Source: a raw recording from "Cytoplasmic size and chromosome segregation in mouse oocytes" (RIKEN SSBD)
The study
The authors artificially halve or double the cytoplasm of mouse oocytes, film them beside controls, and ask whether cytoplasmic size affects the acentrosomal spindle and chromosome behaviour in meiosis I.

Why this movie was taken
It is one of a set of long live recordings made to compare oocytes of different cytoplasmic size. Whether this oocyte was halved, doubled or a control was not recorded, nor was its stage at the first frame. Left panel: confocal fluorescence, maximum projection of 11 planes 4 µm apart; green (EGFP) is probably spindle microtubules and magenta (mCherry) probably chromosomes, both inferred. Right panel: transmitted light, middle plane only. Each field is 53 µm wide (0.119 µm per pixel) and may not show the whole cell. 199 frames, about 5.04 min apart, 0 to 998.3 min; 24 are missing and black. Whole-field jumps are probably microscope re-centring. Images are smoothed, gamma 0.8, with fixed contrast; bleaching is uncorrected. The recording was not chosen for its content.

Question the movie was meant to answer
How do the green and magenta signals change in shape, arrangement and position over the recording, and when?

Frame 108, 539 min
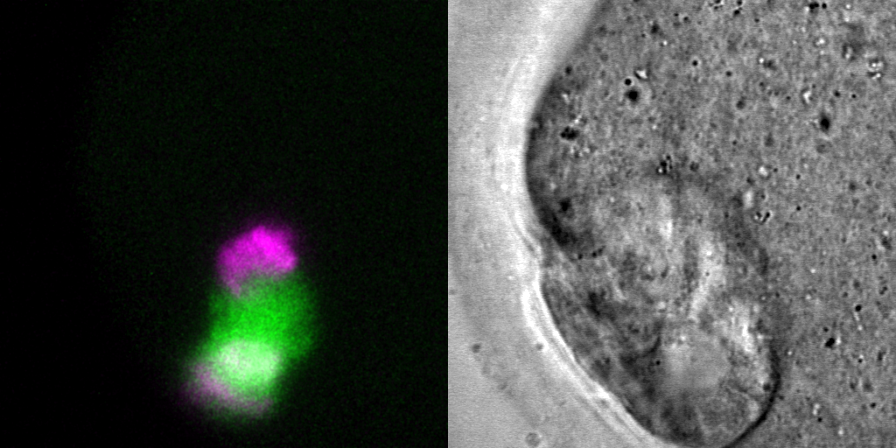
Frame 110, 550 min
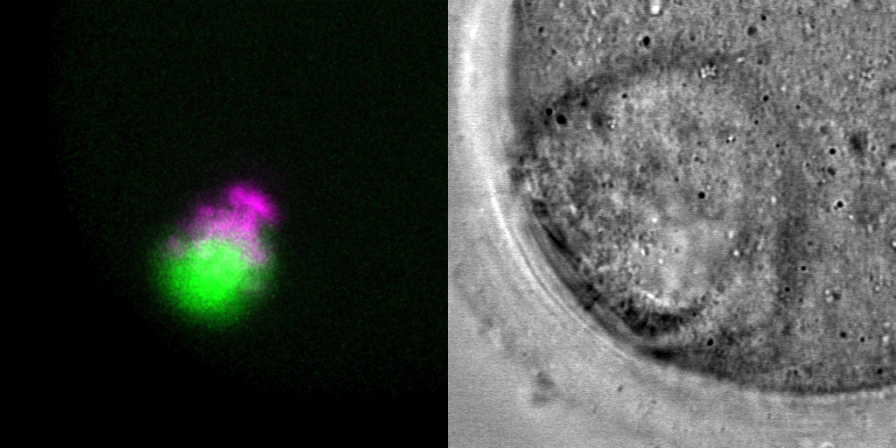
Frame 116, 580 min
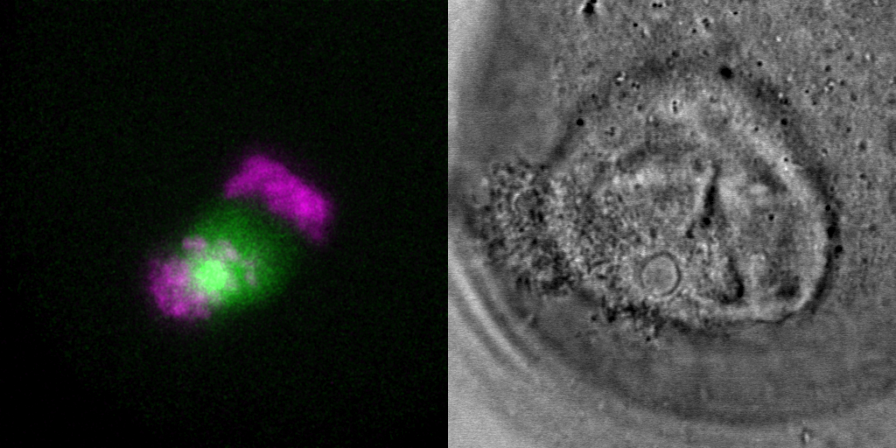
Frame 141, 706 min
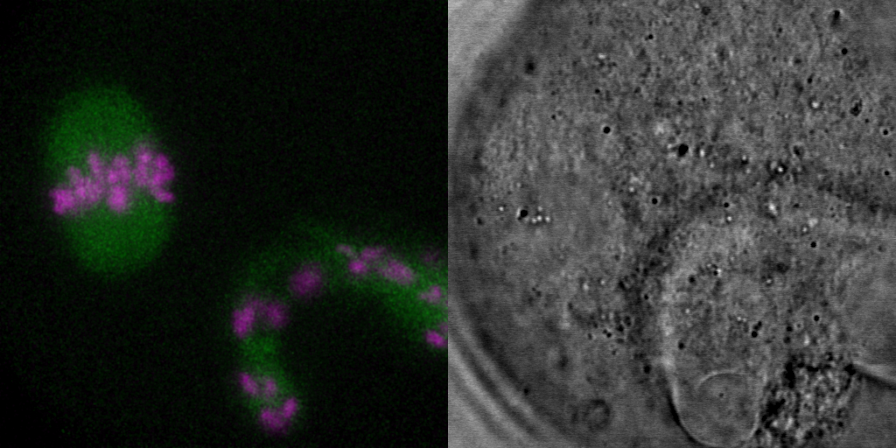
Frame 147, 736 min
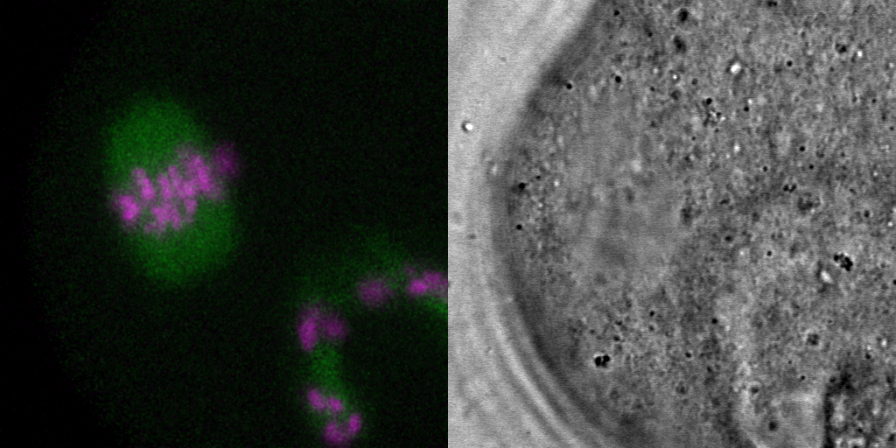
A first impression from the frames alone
The polar body partitions its chromosomes between two lobes, resembling an aborted division. Seen: at 625 and 655 min the sharply bordered round lobe matches the position of one chromosome cluster, while another cluster occupies the elongated lobe. A thin microtubule link carrying one chromosome crosses the neck between them. The round border fades by 676 min, but later frames (817-882 min) still show chromosomes in two lobes. The notes treat the lobe as loose contractility. Inference: this may instead be a cytokinesis-like constriction or pseudocleavage in a cell unable to finish it. The lobe could also have formed passively around chromosomes already spread along the array.

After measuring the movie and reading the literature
Polar body bulges around chromosomes without dividing
In one mouse egg's first polar body (its small discarded sister cell), a smooth round bulge surrounded about half of the chromosomes for nearly an hour, a smaller one later formed at the other end, both borders vanished, and no narrowing waist was seen between the halves.

The tests that would decide the cause cannot be run: there is no membrane, actin or myosin label, no separate planes, and the two frames spanning onset are missing. What follows describes one polar body with two lobe events.

After anaphase I the extruded polar body still holds one chromosome plate at 600 min (frame 120). At 615 min its chromosomes have spread into groups along the cell, with a smooth, granule-poor zone at one end, and from 620-625 min a round border encloses that zone. The first reader was right about what is visible: a 17 µm lobe overlies one group, another lies in the elongated part, and a link with some magenta joins them. Magenta is 51-55% in the lobe and 9-14% in the middle; 80-94% of the earlier plate's signal is recovered.

An aborted division is not supported. The outline has no waist in 4 of 4 traced frames: the middle is about 19 µm wide, like the elongated part, while the same measurement reads a synthetic 10 µm neck correctly. No new plate precedes the separation. The border disappears by 676 min with the outline in focus. At 706-716 min a second closed border, 9 µm across, surrounds chromosomes at the opposite tip and is gone by 721 min. Chromosomes later lie along the whole curved body. A shallow or out-of-plane furrow remains possible.

I favour bleb-like bulging of a contractile polar body, at about 0.6. Several results count against it. The first border lasted about 50 min, long for a bleb, and the lobe did not retract; its smooth content outlived the border. My automated border score did not confirm the timing. No other movie repeated the event after extrusion (0 of 3). Passive bending round a debris clump is the main rival.

Projection matters: magenta is a maximum projection of 11 planes and transmitted light is one plane, so 'inside the lobe' could mean above or below it, and overlapping arms could produce the double contour. This is less likely for the second lobe, which sits at a tip.

Elsewhere, L43 shows a smooth bulge round chromosomes during extrusion and later a clear dome beside them; L43 and L25 fold vigorously; L19 has a small undivided body with two chromosome groups.

The source paper could not be read; its abstract does not mention this. The nearest paper opened reports specialised cortex over chromosomes and in the new first polar body. What is left is a description of one cell, probably ordinary contractility.

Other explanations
1. Passive shape: the soft polar body bends round the debris clump, and the border is an edge of overlapping parts at different depths. About 0.2. For: C-shaped body, one-sided indentation, first border fades without retraction. Against: the closed circle at 706-716 min is at a tip with no second arm visible.
2. Aborted cytokinesis or pseudocleavage, about 0.08. For: about half the magenta on each side, thin link, long lifetime of the first border. Against: no waist in 4 of 4 frames traced (129, 131, 134, 135); a second border at one tip; the middle is reoccupied; no new metaphase plate seen. A shallow or out-of-plane furrow, or one in missing frames 121-122, is not excluded. The decisive tests (RhoA, myosin, centromeres) cannot be run.
3. Internal vacuole or envelope-like compartment, about 0.07. For: closed circle, smooth content, small vacuole-like circles at frame 116 and in L43. Against: much of the lobe edge is the cell outline; green and chromosomes fill it in projection. Depth is unresolved.
4. Imaging artefact, about 0.01: the border is in nine non-missing frames. Unassigned remainder about 0.04.

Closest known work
Nearest opened: PMC3690527 (keyword passages). Same: cortex over chromosomes is specialised (Cdc42-GTP, F-actin) and stays so in the first polar body until after cytokinesis; activated eggs form two protrusions over the two chromatid sets and one remains. Differs: those are protrusions of the egg. What is left as new is only the description of transient round borders around chromosome groups inside one already extruded polar body.
PMC3179692 (opened, keyword passages): separates chromosome-induced cap protrusion from a midzone-induced unilateral furrow in second polar body extrusion. Differs: in the egg, meiosis II.
PMC12800424 (opened): used only to identify the source paper.
PMC4328143 (not opened): contractility gives stable blebs in zebrafish cells; relevant to the long lifetime. PMC7705106 (not opened): loss of Rac or Arp2/3 gives polar body defects in sea star oocytes.
No hit from checks described this; searches cover open titles and abstracts only.

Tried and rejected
Automated border contrast: did not separate bordered from unbordered frames, not used for timing. Lobe against chromosome order: blocked by missing frames 121-122. Depth of cluster against lobe: fluorescence is a maximum projection and transmitted light one plane, not testable. Chromosome counts per lobe: overlap, so magenta fractions used. First hand-read neck widths replaced by traced outlines with a synthetic control. Reading 817-882 min as lasting partition: rejected, the middle is occupied.

